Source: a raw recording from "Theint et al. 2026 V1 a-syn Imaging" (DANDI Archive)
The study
Thy1-jRGECO1a mice were injected in primary visual cortex (V1) with alpha-synuclein pre-formed fibrils, which seed aggregates, or a control solution, then imaged awake through a cranial window over the following months. The authors ask how cortical alpha-synuclein pathology affects spontaneous and visually evoked activity.

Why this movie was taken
It is one of many sessions, here 8 months after injection. The file does not say which injection this mouse got. The awake, head-fixed mouse viewed gratings drifting in one of 8 directions, shown to the opposite eye for 1 s each with 3 s of gray between; onset times and directions are not in the file. Left: jRGECO1a fluorescence in upper-layer V1, brighter when neurons and their processes fire; it does not report aggregates. Right: dF/F of the same field against each pixel's 30th percentile, black 0% to white +91%; faint flickering grain is photon noise. The clip is a 59.6 s excerpt, 150 frames 0.4 s apart, each averaging 4 raw frames, rigidly aligned; motion in depth and bleaching are uncorrected. Pixels 1.1 µm. Nobody chose it for its content; it may be uneventful.

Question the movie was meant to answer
Which cells or processes in this field change brightness during grating presentation, when, and how strongly?

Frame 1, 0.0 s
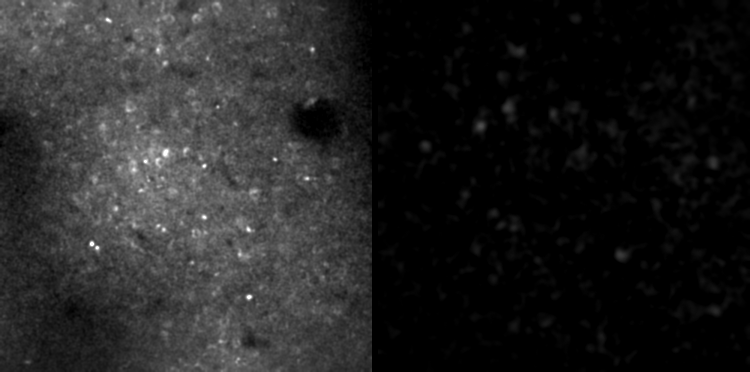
This is a patch of upper-layer mouse visual cortex, where excitatory neurons sit in a dense mesh of dendrites and axons. Each spike opens voltage-gated calcium channels, and the calcium that enters binds jRGECO1a, which brightens quickly and then fades as pumps clear it. In V1 of Thy1-jRGECO1a lines the signal halves in under 0.2 s once firing stops (PMC6181368), so a rise lasting several frames means continued spiking. Many somata appear as faint rings because the indicator fills the cytoplasm and is largely excluded from the nucleus; the haze between them is neuropil. The dark round gap and the shadowed margins are probably blood vessels, in or above the plane. The small, intense spots barely register in dF/F, so they are not strongly active now; they may be indicator held in lysosomes, as known for jRGECO1a (PMC4846379), or autofluorescent lipofuscin, and cannot be read as alpha-synuclein.

In mouse V1, neurons preferring different directions are intermingled, so each grating should recruit a scattered subset, while running and arousal can raise activity more broadly. The experiment asks whether such recruitment persists months after injection.

At this moment the network is mostly quiet. A few soma-sized spots, clustered in the upper-middle part of the field, sit modestly above baseline, consistent with sparse firing or calcium left from earlier spikes. One frame cannot show whether they are rising or falling, or visually driven.

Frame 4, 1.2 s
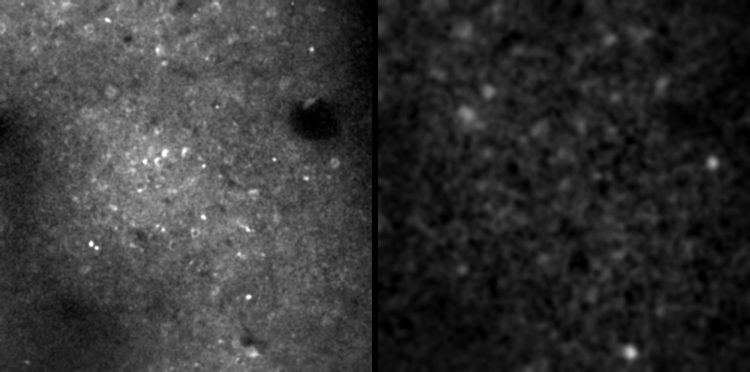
The network moves from a lull into broad activity. The somata that stood out earlier had been falling, and by 0.8 s almost nothing exceeds baseline, which suits calcium being cleared after sparse firing. Then, within one 0.4 s frame, the neuropil brightens by nearly a fifth across the field and a scattered handful of neurons rise well above it: two neighbours in the upper left, one at the right and the strongest near the lower edge. Several match ring-shaped somata in the fluorescence image, as expected for calcium rising in the cytoplasm. The right-hand cell was already weakly active beforehand.

The neuropil rise probably reflects many dendrites and axons active together, with only some somata firing strongly. The intense puncta do not brighten or sharpen with it, which argues against a change of focus or illumination. A grating onset could do this, but so could arousal or running, and one rise without stimulus times cannot decide.

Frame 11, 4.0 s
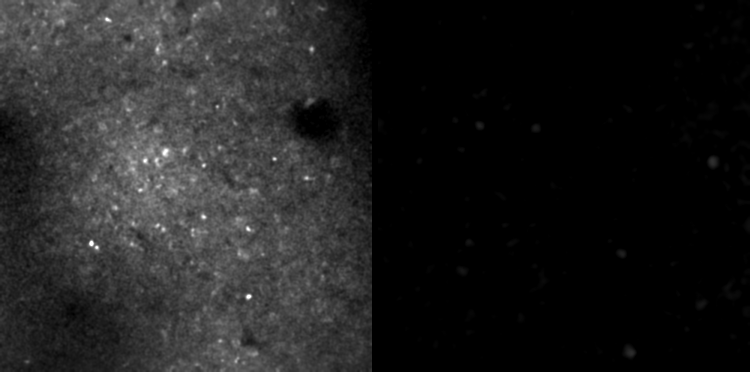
The network stays in an active but shifting state for about two seconds, then goes quiet. Different neurons take turns: one soma near the top flares at 1.6 s and is nearly gone by 2.0 s, another left of centre peaks at 2.4 s, and two close neighbours in the upper left are bright at 3.2 s. One of that pair drops out by 3.6 s while the other lingers. Such short, staggered transients suggest brief spike bursts in individual cells. The right-hand cell stays above baseline throughout, probably through repeated firing, while the one near the lower edge fades.

Firing spread over more than 2 s is not easily explained by a single 1 s grating, so ongoing or arousal-related activity probably contributes.

Between 3.2 and 4.0 s the diffuse signal drops almost everywhere in two steps, leaving only weak somata. The puncta keep their contrast through the drop, so the focal plane held and the neuropil itself probably fell silent. The indicator is fast enough to follow such a stop within a frame or two.

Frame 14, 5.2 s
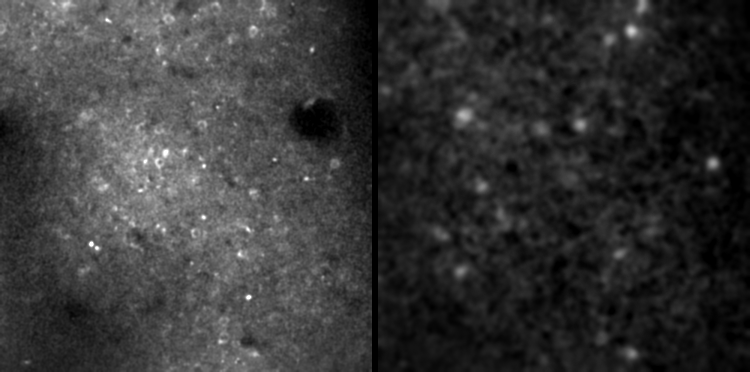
The network stays quiet for almost a second, then becomes broadly active again within a single 0.4 s step. At 4.4 and 4.8 s only faint patches exceed baseline, with a few weak somata toward the lower right. By 5.2 s the neuropil has risen across the field and a scattered set of somata stands well above it: near the top, upper left, near the middle and lower left. The right-hand cell and the one near the lower edge are bright again, so at least some neurons take part in both episodes.

This rise comes 4.0 s after the first, matching the grating cycle, which makes visual drive more plausible; two events could still align by chance, and arousal can accompany them.

The right-hand soma, close to silent at 4.4 s, returns as a clear ring, while the lower-right cells fade. The puncta look alike on both sides of the step, so this exchange is one of firing between cells rather than of tissue through the focal plane.

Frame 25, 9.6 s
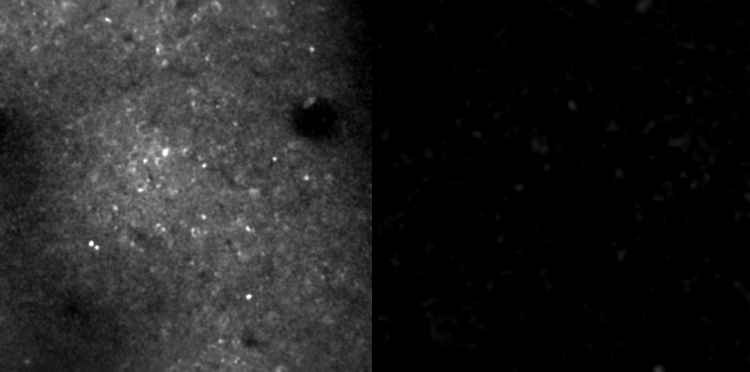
The active episode breaks into staggered bursts in individual neurons and ends with an almost field-wide loss of signal. The upper-left soma stays bright at 6.0 s, dims by 6.8 s and is gone by 7.2 s, while the one near the middle is bright to 6.0 s and lost by 6.8 s. The neuron between them, weakly active at 6.8 and 7.2 s, then gives the strongest transient so far, reaching the top of the dF/F scale at 8.0 s, when the lower-edge cell and two in the left-central field are also bright. It leaves only a trace at 8.8 s, as a brief, intense spike burst followed by calcium clearance would.

By 9.6 s nearly everything is at or below baseline. The right-hand and lower-edge somata and many rings have faded while the intense puncta persist unchanged, as expected if the neurons stop firing and the puncta hold indicator that does not report calcium.

If the 1.2 and 5.2 s rises marked a 4 s grating cycle, a response was due around 9.2 s. The neuropil does rise briefly then, but it is weaker, gone by 9.6 s, and brings in almost no strong somata, so it supports that reading only slightly.

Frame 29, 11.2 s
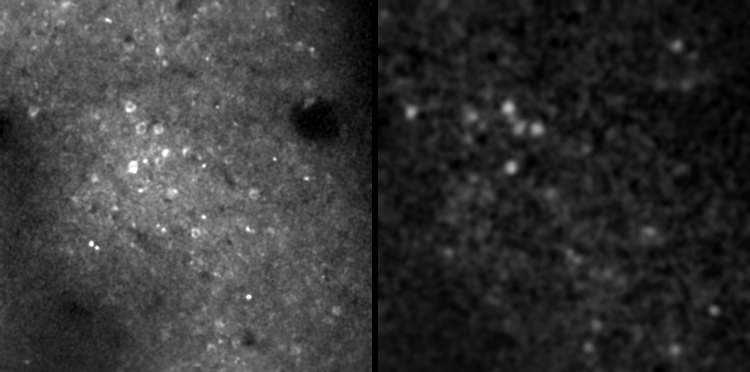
The network stays quiet for about another second, then a local group of neurons switches on. At 10.0 and 10.4 s only weak patches exceed baseline. By 10.8 s the neuropil brightens across the field, and one upper-left soma, another near the left edge and one near the lower edge stand out. The lower-edge cell largely fades by 11.2 s, while two more upper-left somata join and a third below them, left of centre, strengthens; several are clear rings, as expected for cytoplasmic calcium. The left-of-centre neuron carries two bright lobes that light up with it, so they belong to its soma. The group could share input or tuning, but one episode cannot show that.

The surrounding puncta look the same from 9.6 to 11.2 s, so these cells brighten through firing rather than by moving into focus.

This onset comes about 5.6 s after the last strong one, so the strong field-wide rises have not so far kept a strict 4 s rhythm. Arousal or ongoing activity remains plausible.

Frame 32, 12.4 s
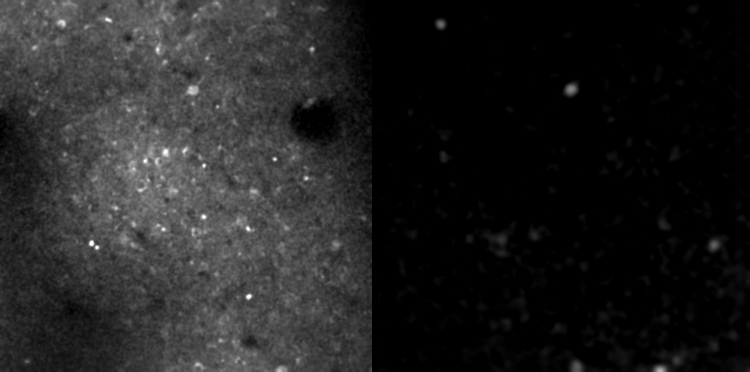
The upper-left group switches off cell by cell, and activity then appears in a different scattered set of neurons. By 11.6 s the two close neighbours and the soma below them have lost most of their signal, while the uppermost cell stays bright and then fades by 12.0 s. The left-edge soma outlasts them, disappearing only by 12.4 s. These unequal durations suggest separate brief bursts followed by calcium clearance, rather than one uniform group response. The neuropil dips at 11.6 s and rebounds for a single frame at 12.0 s without reviving the group.

At 12.4 s the neuropil falls to or below baseline almost everywhere, yet a soma near the top brightens abruptly, with a thin process beginning to show beside it, and others stand out at the upper-left corner, the right and the lower edge. Several of these were already weakly raised at 12.0 s. Nearby puncta keep their place and brightness, so these cells have started to fire while the rest of the field falls quiet. Activity that runs against the neuropil in this way is hard to assign to a grating.

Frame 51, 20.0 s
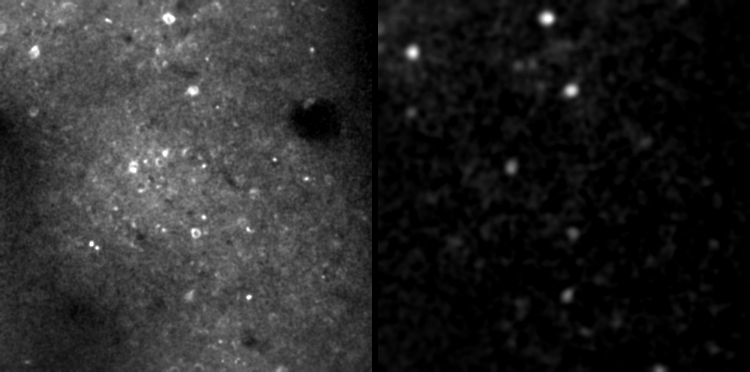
One neuron near the top enters a prolonged high-calcium state while its neighbours fire in shorter, staggered bursts. Already raised at 12.4 s, it strengthens by 13.6 s, pauses at 14.4 s, stays near the top of the dF/F scale from about 15 to 18 s and dips at 19.6 s without returning to baseline. A thin process leaving it, probably a dendrite, brightens too. Puncta around it do not change, so this is the cell's own calcium.

jRGECO1a clears faster than this after a brief burst, so repeated firing is likely; impaired calcium handling is possible, but one cell cannot be linked to alpha-synuclein. The elevation outlasts a whole 4 s grating cycle, so one grating does not explain it.

The topmost soma pulses at 15.6 s, tops the scale at 18.4 s, dips at 19.2 s and recovers by 20.0 s, as an upper-left cell brightens. A soma near the right edge is bright at 18.4 to 19.2 s.

The left-of-centre neuron of 11.2 s follows a different timetable: it rises weakly at 15.6 s and strongly at 18.8 to 19.6 s. Peaks at 11.2, 15.6 and 19.6 s are about one grating cycle apart, a hint of visual drive. The neuropil rises only modestly.

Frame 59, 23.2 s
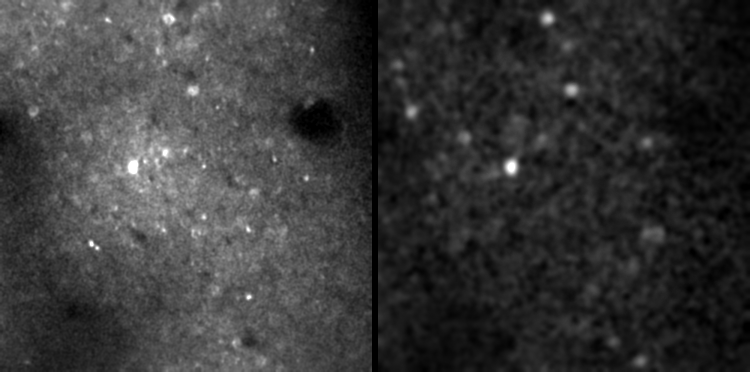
The two persistently active neurons near the top fire through most of this interval, weakening only as activity passes to another cell. The lower of the two climbs again by 20.4 s and stays near the top of the scale to 22.0 s with its thin process lit, which supports renewed firing over slow calcium clearance alone. The topmost soma dips at 20.8 s, recovers to 22.0 s, and then both weaken without switching off.

The upper-left cell decays from 20.4 s, consistent with the end of a burst. The left-of-centre neuron, undetectable from 20.8 to 22.4 s, returns by 22.8 s and surges by 23.2 s, about 4 s after its last rise. That makes four such rises since 11.2 s at roughly the grating interval, so this neuron is now a good candidate for a visually driven cell. A cell below the dark gap flares and largely fades within 0.4 s.

The neuropil also climbs across the field from 22.8 s, to one of its highest levels so far at 23.2 s, probably reflecting shared visual or arousal-related input. The puncta hold steady through this, so both the surge and the neuropil rise reflect activity.

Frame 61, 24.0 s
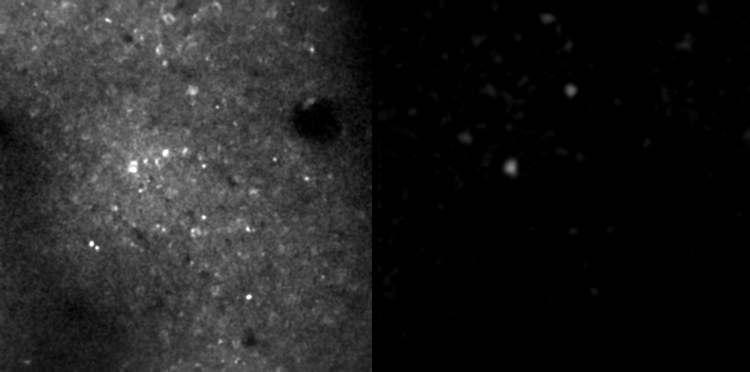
The network stays active for another 0.4 s, then most of its signal collapses within one step. At 23.6 s the left-of-centre neuron is still at the top of the dF/F scale, and a short process beside it, perhaps a proximal dendrite, brightens too. Both neurons near the top are bright at 23.2 and 23.6 s, still part of their long active state. A lower-field soma flares as a ring at 23.6 s and is lost by 24.0 s.

By 24.0 s the neuropil is at or below baseline almost everywhere, while the left-of-centre cell and the lower of the top pair remain moderately raised, consistent with residual calcium or continued firing. The topmost soma dims back to a faint ring. The puncta beside the left-of-centre cell keep their places and brightness, so the collapse is an abrupt end to firing across neurons and neuropil, which this fast indicator can follow within a frame.

The broad rise from 22.8 to 23.6 s lasted about as long as one grating. It is out of step with the rises at 1.2 and 5.2 s but coincides with the left-of-centre neuron's roughly 4 s rhythm since 11.2 s, so visual drive is now plausible, though still unproven.

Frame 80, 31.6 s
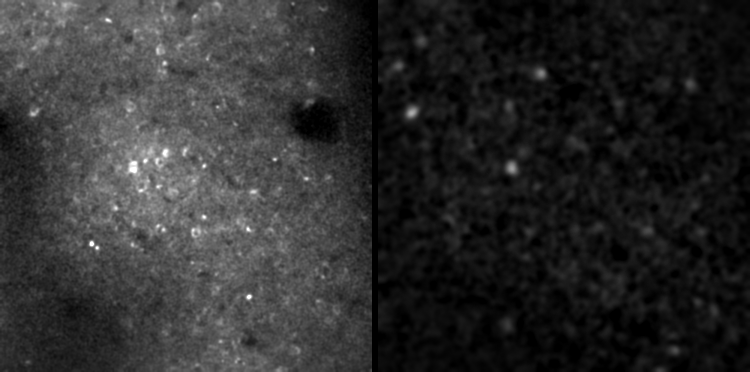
The network goes quiet, then brightens broadly twice, before a few scattered neurons stand out over a modest background. By 25.2 s the cells active at 24.0 s are down to traces, as expected when firing stops and calcium is cleared. The neuropil climbs to a peak near 26.8 s, falls by 28.0 s and is raised again from 29.2 to 30.4 s, probably through shared visual or arousal-related input. The central ring-shaped soma brightens at 26.0 to 26.8 and 30.4 s, but is weak between and afterwards. No cell repeats the earlier prolonged activity.

The left-of-centre neuron rises again with both episodes, to about half the dF/F scale at 26.8 and 31.6 s, and is silent by 28.8 s in between. Its two bright lobes dim and brighten together with the soma while the puncta beside it do not, so they are part of this cell and its changes are calcium. Peaks near 19.6, 23.4, 26.8 and 31.6 s keep it close to the 4 s grating cycle.

At 31.6 s a left-edge soma also brightens sharply, probably a spike burst, and a neuron near the top, distinct from the earlier pair, strengthens. Without stimulus times, neither broad rise can be assigned to a particular grating.

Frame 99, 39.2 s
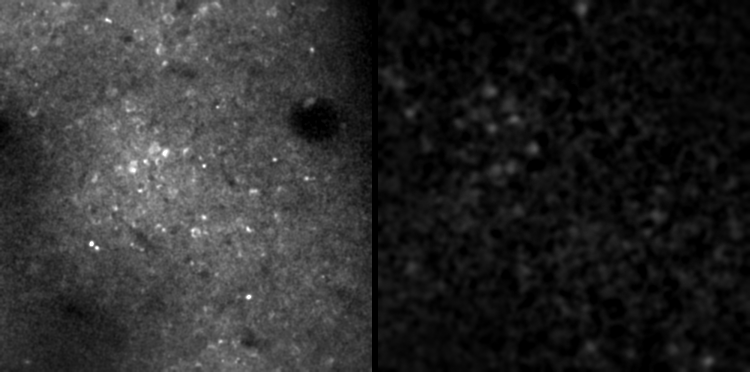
The network passes activity between separate small sets of neurons, with a strong broad rise at 35.2 s and weaker ones around it. By 32.0 s the 31.6 s cells are nearly silent, consistent with spike bursts ending and calcium being cleared. At 34.8 to 35.2 s the neuropil brightens across the field and the left-of-centre neuron surges near the top of the dF/F scale, then is lost by 36.0 s as the whole field falls silent. Neighbouring puncta stay the same, so both the surge and the silence are changes in firing.

After this silence the neuropil recovers by 37.2 s. A lower-right ring-shaped soma is active at 36.8 to 37.2 s, whereas an upper-left soma reaches the top of the scale at 37.6 s and is gone by 39.2 s. These staggered transients suggest independent bursts.

At 39.2 s a cluster of somata in the left-central field is weakly raised over quiet neuropil, through sparse local firing. The left-of-centre neuron shows a small rise among them. It is much weaker than at 35.2 s but 4.0 s later, so this cell still follows the cycle; gratings of different directions could drive it unequally.

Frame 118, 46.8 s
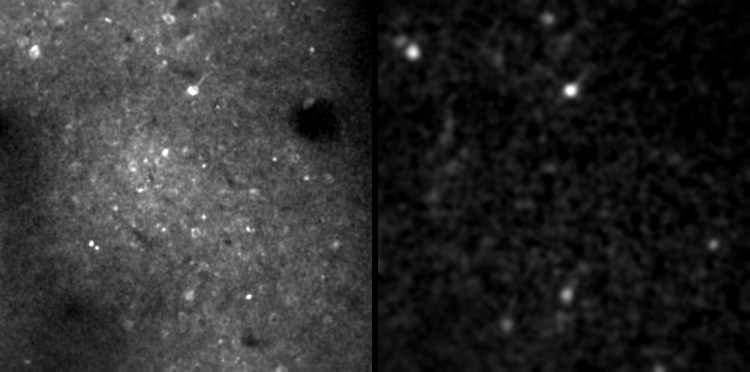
The network fires in one more broad episode, goes silent, and then two neurons begin a stronger, sustained rise. A neuron near the top with a process is bright at 40.4 s and gone by 41.6 s, and the left-of-centre neuron flares at 40.8 s. At 41.2 s the neuropil rises together with a bright upper-left soma and several rings around the middle. All of this is gone by 42.4 s. At 43.2 s two upper-middle somata fire and the left-of-centre neuron gives a small rise, again 4.0 s after its last small one at 39.2 s.

By 45.2 s the neuropil is well below baseline and the left-of-centre cell is silent, while nearby puncta are unchanged. Meanwhile the thin-process cell of the earlier prolonged episode climbs from 44.4 s to the top of the dF/F scale by 46.0 s. The upper-left cell that was bright at 20.0 s follows, the topmost soma flickers on, and a lower-field soma strengthens at 46.8 s.

These cells were also active together between about 13 and 23 s, so the same small group has come back into play. Shared input or a change of brain state could do this; with the neuropil only modestly raised, a grating alone would not be expected to favour one set for so long.

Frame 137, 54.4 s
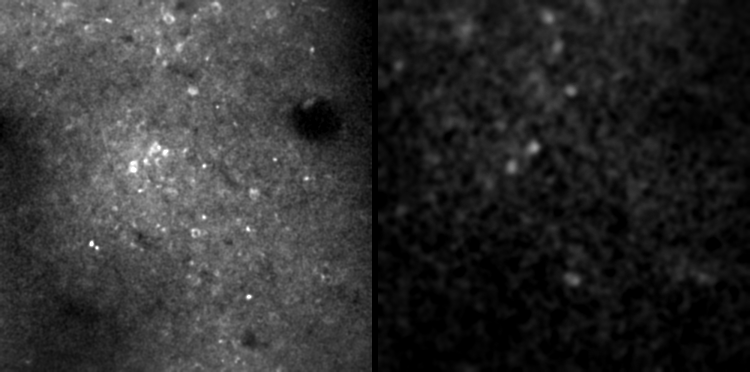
The thin-process neuron near the top stays in a second prolonged high-calcium state, then comes down, while the topmost soma fires in shorter bouts. The first peaks again at 50.4 s with its process lit, fades through 53.2 s and is weak by 54.4 s. It peaks while most neuropil is near or below baseline, so its firing is probably decoupled from the population. Raised since about 44.4 s, it outlasts two grating cycles, so a single 1 s grating cannot explain it.

The topmost soma tops the scale at 47.6 to 48.0 and 52.4 to 53.6 s, sinking in between to a low near 50.8 s. Both bouts accompany modest neuropil rises, suggesting shared input or arousal. Its nucleus stops showing as a dark centre only when the surrounding cytoplasm is brightest, so this is strong firing rather than a shift of focus.

The upper-left cell dims, rebounds at 50.4 s and fades. At 51.6 s the neuropil jumps for a single frame with several somata, and a few lower ones, including a right-hand ring, stand out at 52.0 s.

The left-of-centre neuron rises at 47.6 and 51.6 s, continuing its 4 s rhythm from 43.2 s, and then stays intermittently raised to 54.4 s, when a close neighbour joins it. Nearby puncta are steady, so both are firing.

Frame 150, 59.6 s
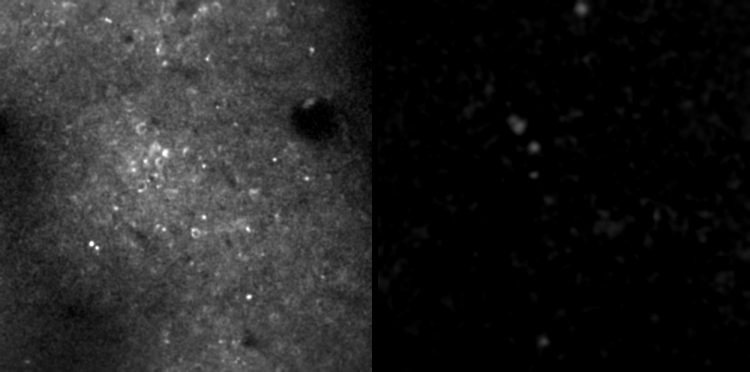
The network rises broadly twice more, fragmenting into weak, scattered firing after each. By 55.2 s the neuropil brightens and the left-of-centre neuron reaches the top of the dF/F scale, with a short process lit, as in a strong burst. It is still bright at 55.6 s and down to a trace by 56.0 s, a fall that neuropil shares, as expected when firing stops and this fast indicator releases its calcium. The central ring-shaped soma is active at 56.0 to 56.8 s, when an upper-left neuron also flares. The field is silent at 57.2 s.

This is the same soma that surged at 23.2 and 35.2 s. It has risen at or within 0.4 s of every 4 s step since 11.2 s, including a small rise at 58.8 s, although extra bursts such as those at 18.8, 40.8 and 53 to 54 s fall between. Most of its signal falls in a window of about 1.2 s in each cycle, close to the length of a grating. It is therefore probably visually driven, with rises of unequal size that direction preference could explain.

A left-central group is weakly raised from 58.0 s, and the neuropil climbs to a second broad peak at 58.8 s. By 59.6 s it is near or below baseline, while the puncta keep their contrast.

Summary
Excitatory neurons in upper-layer V1 admit calcium when they spike, and jRGECO1a reports it until pumps clear it, with a half-decay under 0.2 s in Thy1 lines (PMC6181368). Activity here passed between small, scattered sets of neurons over a fluctuating neuropil signal. The neuropil rose broadly at about 1.2, 5.2, 10.8-11.2, 18.4, 22.8-23.6, 26.8, 29.2-30.4, 35.2, 41.2, 51.6, 55.2 and 58.8 s, probably when many dendrites and axons were active together, with quieter spells between. Most somata brightened for about 0.4-2 s, as brief spike bursts would produce. A left-of-centre neuron did so about every 4 s from 11.2 s on, with some extra bursts between. One near the top instead held high calcium from about 12.4 to 23.6 s and from 44.4 to about 54 s, with brief dips. The topmost soma was active at 18.4-23.6 s and again at 47.2-48.0 and 52.4-54.0 s. The abrupt field-wide drops (such as 4.0, 9.6, 12.4, 24.0 and 36.0 s) left the intense puncta unchanged, so they are probably real falls in activity rather than movement in depth.

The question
The movie answers this partly. Scattered somata, a few short processes and the diffuse neuropil change. The strongest somata reach the top of the scale, at least about +91% (for example 8.0, 15-18, 23.2-23.6, 37.6, 46-48, 52.4-53.6 and 55.2 s); the neuropil is about 15% brighter in its brightest frames than in its dimmest. Onsets and directions are missing, but a 4 s rhythm is present in the neuropil and most clearly in the left-of-centre neuron, which brightens in a window of about 1.2 s in each of 13 successive cycles. Several other cells share that phase. The rhythm also appears in other grating sessions of the study and not in a black-screen session of this mouse, so it is probably visual, although whether the window marks grating onset or offset is unknown. The 1.2 and 5.2 s rises fall about 2 s out of phase with it, and the prolonged activity outlasts whole cycles, so ongoing or arousal-related activity is mixed in. Nothing here links activity to alpha-synuclein.

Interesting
1. The thin-process neuron near the top stays high for about 10 s, twice, even while the neuropil is low. The topmost soma, an upper-left cell and a few others are active in the same two periods, while some cells active earlier, such as the right-hand ring, are quieter. Repeated firing of a recurring group, perhaps set by brain state, is likely; slow calcium clearance is possible. I am fairly sure of the elevation, not its cause. Targeted electrical recording with imaging and running and pupil records would separate these, and comparing fibril- and control-injected mice would test a link to pathology.

2. The left-of-centre neuron follows the 4 s grating interval from 11.2 to 58.8 s, with rises of unequal size. This could be a visual response scaled by direction. Confidence in the rhythm is high, in its visual cause moderate. Aligning the whole session to stimulus times and directions would test it and give its tuning.

3. Intense puncta persist with little activity-like change, many clustered left of centre. They could be indicator in lysosomes, which is known for jRGECO1a and reports calcium poorly there (PMC4846379), or lipofuscin. Their persistence is clear, their identity is not. Spectral imaging, unlabelled littermates and post-mortem staining for LAMP1 and phosphorylated alpha-synuclein would distinguish these.

